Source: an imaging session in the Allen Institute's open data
# An echo in the resting visual cortex

When a striped pattern vanished from the screen in front of this mouse, activity in its visual cortex first dipped. Then, about a third of a second later, a scattered set of neurons in two visual areas fired together, whether or not anything new had appeared. While the patterns kept a steady rhythm, this burst, called the echo here, came on about half the occasions when the mouse sat still and almost never when it ran.

The experiment was built to look for prediction, and the echo makes a convincing counterfeit of it. It arrives just when the next stimulus is due, and it appears when an expected stimulus is left out. Yet its timing and content both point back to the pattern that has gone. Throughout this session, what the neurons did depended far more on the last half second of vision and on the animal's state than on whether an event was expected.

## The circuit and the experiment

The primary visual cortex (V1) receives the eye's signals through the thalamus and exchanges them with the neighbouring lateromedial area (LM). Both were imaged together for 74 minutes in a four-month-old male mouse, each at four depths between about 50 and 410 µm. A fast calcium indicator, confined largely to cell bodies, reported the activity of 1,675 neurons: 811 in V1 and 864 in LM. The label marks excitatory and inhibitory cells alike. Activity is given in standard deviations (SD) of each cell's own fluctuations.

The mouse had no task. For 28 minutes it watched drifting gratings in a fixed order of directions: 90°, 45°, 0°, 45°, then a grey pause, each lasting 0.27 s. In 140 of the 1,248 cycles the third item was replaced, 35 times each, by a 90° grating, a 45° grating, grey or a uniform flash (a stripeless change in brightness, to judge from the stimulus settings). Before and after came isolated gratings in 14 random directions, one every 0.7 s, with some left out. Later came a gapless random stream with occasional blanks, a single grating repeated at irregular intervals, replayed visual motion, a film and small patches for mapping receptive fields.

The mouse ran for 32% of the time, mostly in bouts lasting minutes, so the same cells met the same stimuli in two very different states. All measurements below come from this one session. Other work is cited as such, and the mechanisms are interpretations.

## 1. A vanished grating leaves a dip and then a burst

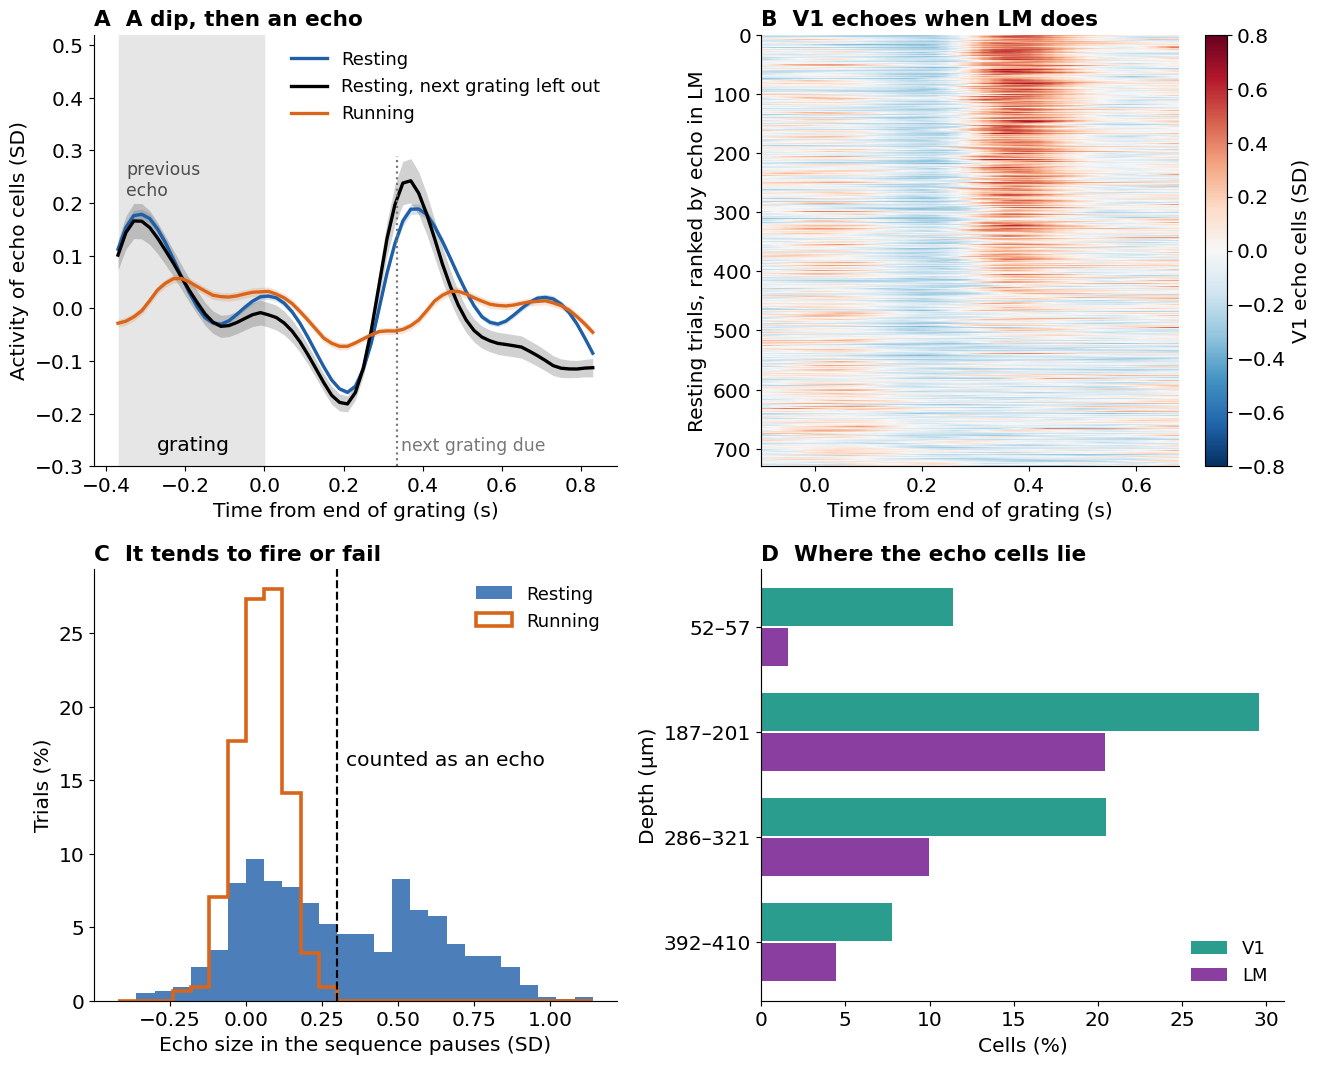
In the resting mouse, 272 neurons (16%) fired a clear delayed burst after an isolated grating ended. Their activity fell to a minimum 0.21 s after the screen turned grey, was halfway up by 0.29 s and peaked at 0.36 s (panel A). These echo cells were found most often about 200 µm down, where they made up 30% of V1 neurons and 20% of LM neurons. At about 400 µm they made up only 8% and 4% (panel D). Much of this gap reflects dimmer images at depth, since adding matching noise to the upper cells closed more than half of it.

The next grating did not cause the burst. When that grating was left out, the echo still came on 32 of 46 occasions. Nor were the cells keeping time with the rhythm, for one beat later, with no grating to end, it came on only 4 of 52. Its halfway point stayed at 0.29 s after the end of a grating in the isolated presentations, the fixed sequence and the random stream, although these differed in both grating duration and rhythm.

The echo behaved like a single event shared across the two areas. Its sizes fell into two overlapping groups, failures near 0.1 SD and bursts near 0.6 SD (panel C), and a rise of more than 0.3 SD is counted here as an echo. One followed 56% of 730 isolated gratings at rest, and success on one trial said nothing about the next. V1 and LM succeeded and failed together (panel B), with a trial-by-trial correlation of 0.73. When LM echoed, even V1 cells that took no part in the burst had dipped more deeply beforehand. The burst was four times larger in the echo cells than in the tissue around them, so it was not background glow.

A shared dip followed by a burst at a fixed delay suggests a rebound from inhibition. Mouse visual cortex is known to produce 3–5 Hz oscillations after visual stimuli (Einstein and colleagues, 2017), and such rhythms have been tied to the loop between thalamus and cortex (Nestvogel and McCormick, 2022). The echo may be one beat of that rhythm. A common thalamic drive would explain why both areas fire together, but the thalamus was not recorded, and V1 could simply be driving LM.

## 2. The echo carries a trace of what has gone

Which cells joined the burst depended on the isolated grating that had just ended. On held-out trials, the echo identified that grating among 14 directions 30% of the time. Shuffled labels gave 8%, and the same moment on trials without an echo gave 14%. Directions also differed in their power to trigger it: 90° and its opposite, 270°, did so on 71% and 75% of trials, and the others on 41–64%.

The trace was no simple replay. Sixty-two echo cells had a clear preference among the vanished gratings, and it was fairly repeatable, with a median correlation of 0.49 between separate sets of trials. Yet it correlated only 0.1 to 0.3 with the same cell's preference while the grating was on the screen. Nor did the trace carry over to the sequence, where the echo after 45° resembled that after an isolated 45° no more than those after other directions.

The echo cost the next stimulus little. A grating that arrived on its heels evoked a 13% weaker direction-specific response in the other neurons. They still identified it 87% of the time, against 89% when there had been no echo.

Late, orientation-selective activity after a flashed grating is known in mouse V1, though it is slower, lasting from about 0.4 to 2 s (Funayama and colleagues, 2015). One guess for the brief version seen here is that the rebound supplies a general push, and the grating's after-effects decide who crosses threshold. Cells that had been inhibited, or that respond to its negative afterimage, would be favoured. That would give a pattern that is specific to the grating but only loosely like the original response.

## 3. Running abolishes the echo and strengthens responses to gratings

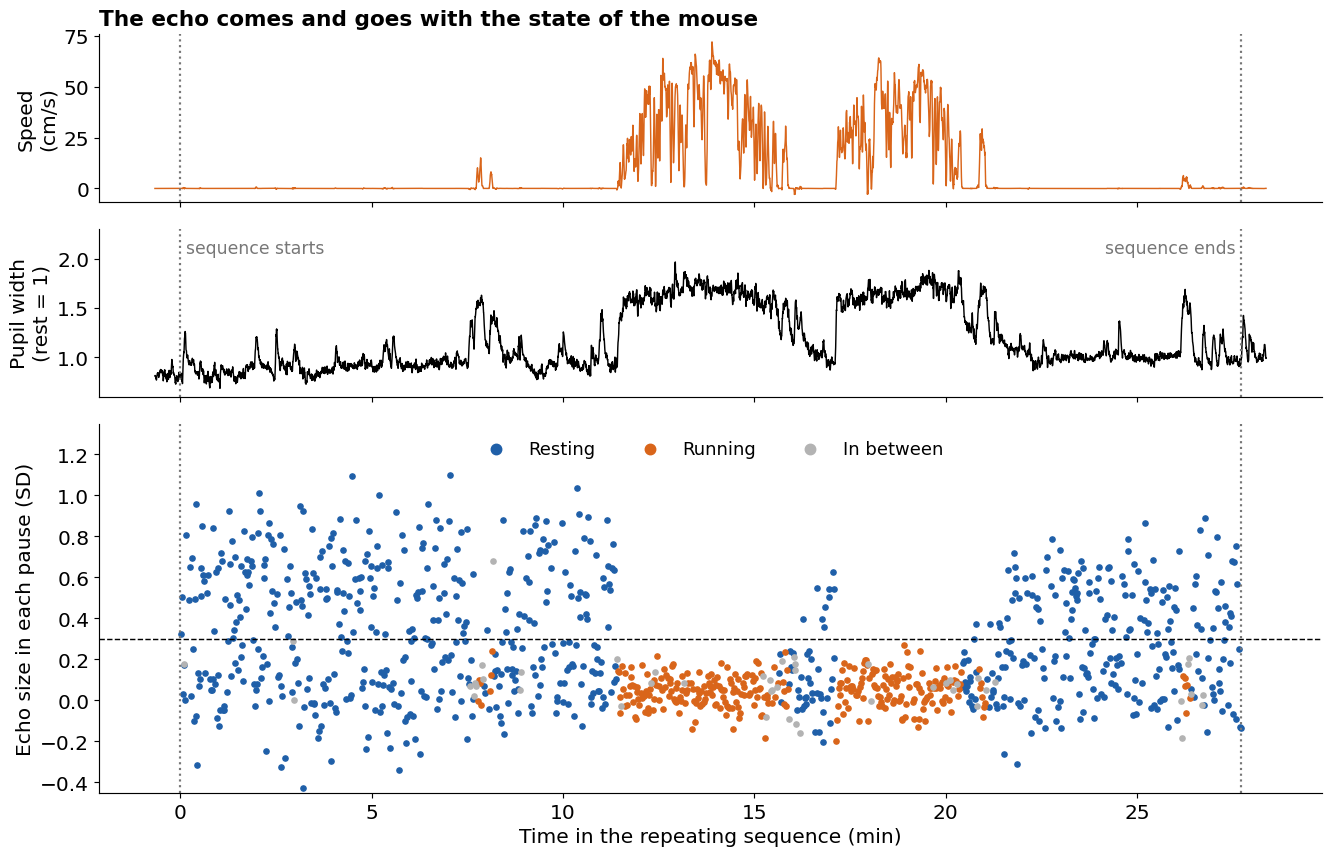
The sequence offered the same grey pause more than a thousand times. The echo filled 349 of 749 such pauses when the mouse rested and none of 311 when it ran. It disappeared with each of two long running bouts and returned after each, so slow drift in the recording cannot account for the change. After isolated gratings, too, it appeared on only 3% of running trials.

The cells had not become harder to drive. Among neurons that followed the sequence strongly, running enlarged the response by a median factor of 1.7 in V1 and 1.3 in LM. Shared fluctuations shrank: at the two middle depths of V1, the mean correlation between pairs of cells, apart from their common stimulus response, fell from 0.023 to 0.006. In the random stream a simple readout of the population identified the current grating 85% of the time during running and 68% at rest. Stronger, less correlated responses during running are a standard result. Here they came with the loss of a whole late component of the response.

The likely cause is the arousal that accompanies running, which would hold thalamic and cortical cells too depolarised to pause and rebound. The pupil, 1.7 times wider during running, gives only partial support. In the sequence, a still mouse with a widened pupil echoed in 13% of pauses, against 52% with a narrow one. After isolated gratings the difference was much smaller, 47% against 57%.

One result does not fit a simple rebound. When a single grating was repeated at irregular intervals, the echo followed only 7 of 100 resting trials. The mouse was more aroused then, and immediate repetition slightly weakened the echo elsewhere too, but neither is clearly enough. A steady rhythm may help prepare the circuit to rebound, even though the end of the grating sets the timing. Some published oscillations also differ from the echo in that they can persist during movement and arousal (Gao, Lim and Chubykin, 2021).

## 4. Broken expectations add almost nothing

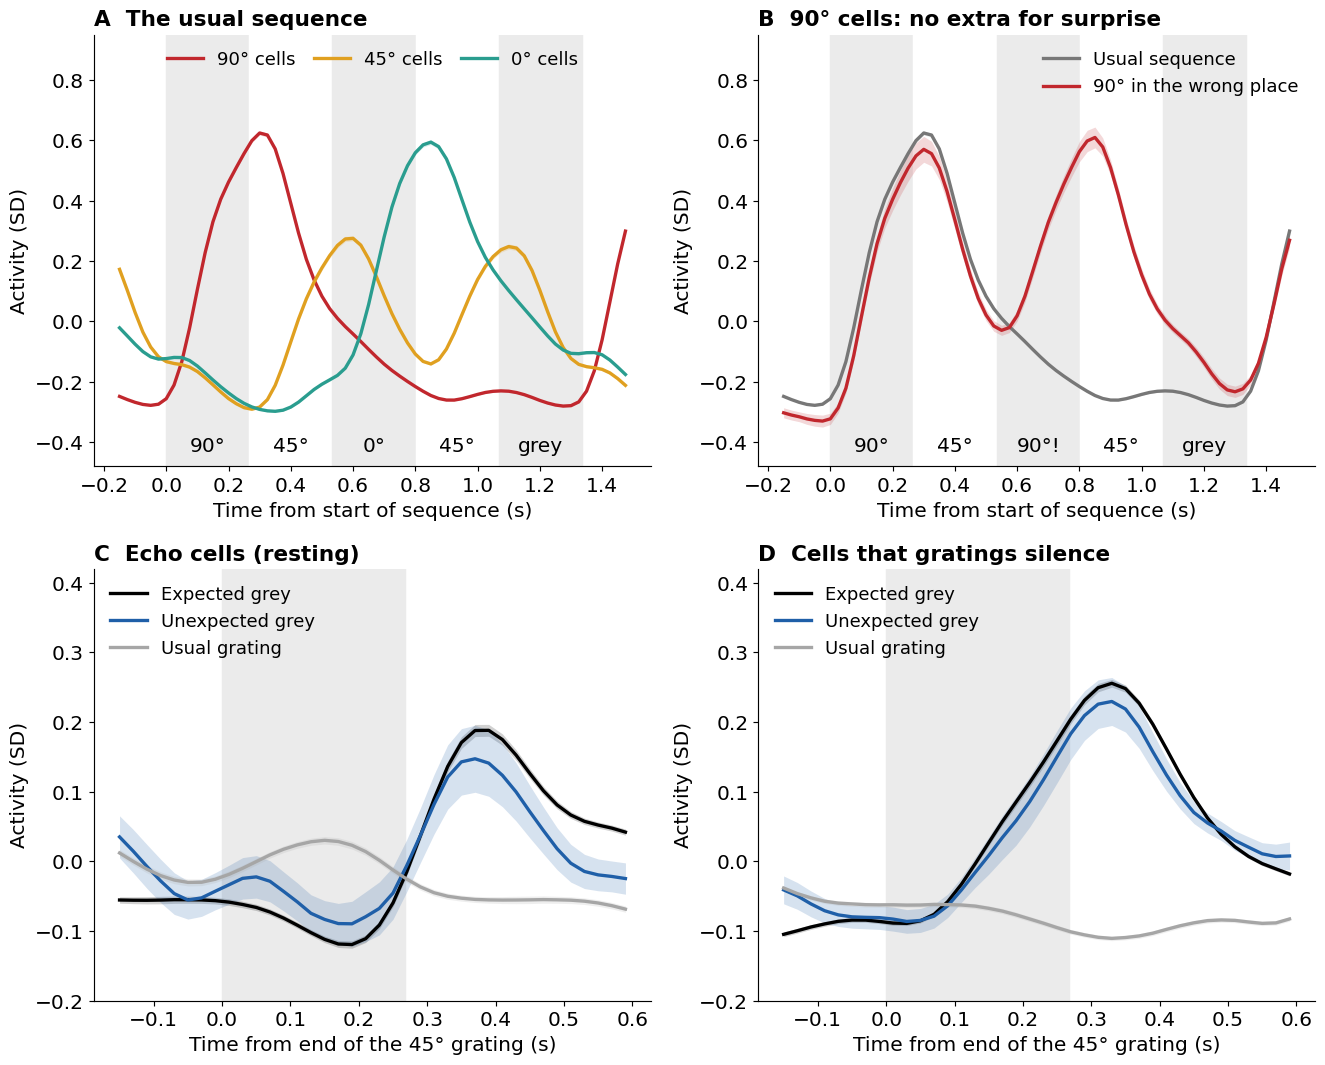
Cells tuned to each direction took turns as the sequence passed (panel A). A misplaced 90° grating raised the activity of 257 neurons and lowered that of 160, which might look like a large error signal. But the 123 cells that preferred 90° simply responded to their grating (panel B). Their response was 92% of that to the expected 90° at the start of the cycle (95% confidence interval 84–100%). It was 106% of that to the same grating in the random stream (92–120%). Only five of the 257 exceeded both comparisons.

Predictability alone did not weaken responses. The 0° grating, which arrived on schedule 1,108 times, drove its cells to 103% of their response in the random stream. When it was left out, those cells did not fill it in. The 45° cells, however, reached only 60% of their response in the random stream (53–72%). Their grating was no more predictable than the others but came twice as often, so accumulated adaptation is the likelier cause.

Omissions allow the cleanest test, because every cycle contains a matched control. The unexpected grey and the expected grey both follow a 45° grating and last equally long. The unexpected grey excited 175 neurons, but only eight of them responded more to it than to the expected one. On held-out trials, the best omission responders gave 95% of their response to the ordinary pause. The echo followed 42% of resting omissions and 47% of resting pauses (panel C). Echo cells made up 55 of the 175, and another 30 belonged to a second group, described next (panel D).

The pupil ignored the substitutions too, changing by 0.7 ± 1.0% in width at rest. It did widen by 61% when the sequence began and by 54% when it ended. Those are two single events, but fewer than 4% of comparable resting periods held so large a change. The mouse may have noticed a new rhythm while overlooking a wrong item within it.

The flash aside, ordinary tuning and responses to the end of a stimulus thus explain nearly all the apparent surprise. This is a result about half an hour of passive viewing. After four days of training, Knudstrup, Martinez and Gavornik (2024, preprint) also found no error response to substituted items in V1. They did find extra activity when one item was held on the screen in place of the next. The nearest case here, the extra 45° grating, drove its cells to 104% of their usual response (82–126%). An immediate repeat in the random stream cost about a quarter, so adaptation could be hiding a modest boost.

## 5. The LM patch holds more cells that prefer a screen without stripes

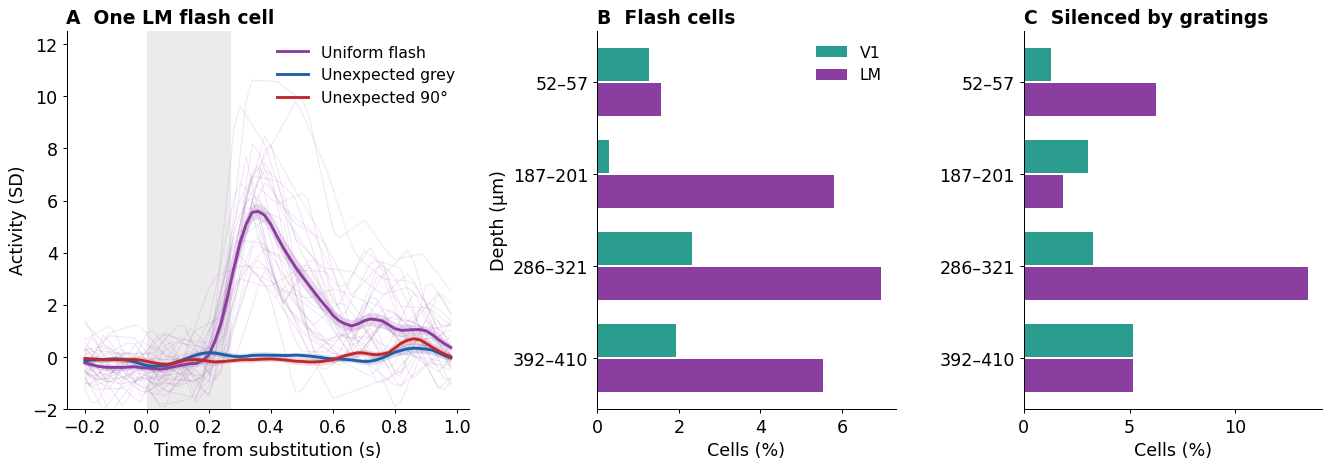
Seventy-eight neurons were suppressed by gratings of nearly every direction and were most active on grey. They were concentrated at 286 µm in LM, where they made up 13% of neurons, against 3% at the nearest depth in V1 (panel C). Their response to an unexpected grey was 94% of that to an expected one. In pauses without an echo, such cells began to rise 0.1–0.15 s after the grating ended. When an echo came, its dip held them down too, until about 0.27 s, and about a third of them then joined the burst.

The cortex therefore has at least two ways to mark a gap. One is prompt, grows with running and probably reflects release from inhibition driven by contrast. The other is late, collective and largely confined to rest, and it overrides the first. Suppression by high-contrast gratings is known in VIP interneurons (Millman and colleagues, 2020), but the identity of these LM cells is unknown.

The uniform flash divided the areas more sharply. It drove 49 LM neurons (5.7%) and 10 V1 neurons (1.2%) beyond their responses to both the usual grating and grey (panel B). Of the 27 cells with the largest responses, 26 were in LM. The most striking cell of the session, also at 286 µm, answered all 35 flashes, reaching an average of 5.6 SD after 0.36 s (panel A). It ignored the equally rare omissions and misplaced gratings.

As a group, the flash cells responded about as strongly to the last dozen flashes as to the first dozen. They are probably tuned to broad changes in brightness, which they could obtain by pooling input over a large region of space. The flash never appeared outside the sequence, so a contribution from its rarity cannot be excluded. The two imaged patches also looked at places about 15° apart, which could add to the difference between areas.

## 6. One grating adapts its cells for about a second, and half an hour leaves little mark

When an isolated grating happened to repeat after 0.7 s, its preferred cells responded about 15–20% less. With one other grating in between, 1.4 s after the first, the loss had gone. Such quick recovery would fit short-term synaptic depression, and it would explain how neurons driven once in a 1.3 s cycle can follow it for so long without tiring.

Between the first and last five minutes of the sequence, resting responses changed by −7% in the 90° cells and +1% in the 0° cells. The 45° cells lost 26% of their response to the first 45° of each cycle but none to the second. That loss vanished after a brief run near the end, which points to state rather than fatigue. The echo filled 57% of quiet pauses at the start and 53% at the end.

Afterwards, resting responses to isolated gratings were larger than before, by a factor of 1.4. The factor was the same for the three directions in the sequence and the eleven outside it, so the gain was not learning of the sequence. It persisted at matched pupil widths, but a shift in gaze or a few micrometres of drift in focus could have contributed. The echo followed 58% of isolated gratings before the sequence and 55% after. It was not acquired during the sequence, although experience on earlier days could have shaped it.

## 7. Almost every clearly active neuron was touched by vision

Only 136 neurons (8%) showed no detectable response to the gratings, the sequence, the patches or the film. They made up about a fifth of the cells in the shallowest and deepest planes, and under 2% at the middle depths. Nine in ten of them barely rose above the recording noise at any time, so they may be quiet cells or merely dim ones. Of 930 neurons with clear calcium transients, just five responded to none of these stimuli.

No single test revealed this. The small patches affected 38% of all cells, the film 71% and the full-screen gratings 77%. Many of these effects were small, and some were suppression. Probably most neurons here receive some visual influence through the local network, even when the screen never shows what would drive them best. For some, a large part of that influence arrives after the stimulus has gone, and only if the mouse is sitting still.

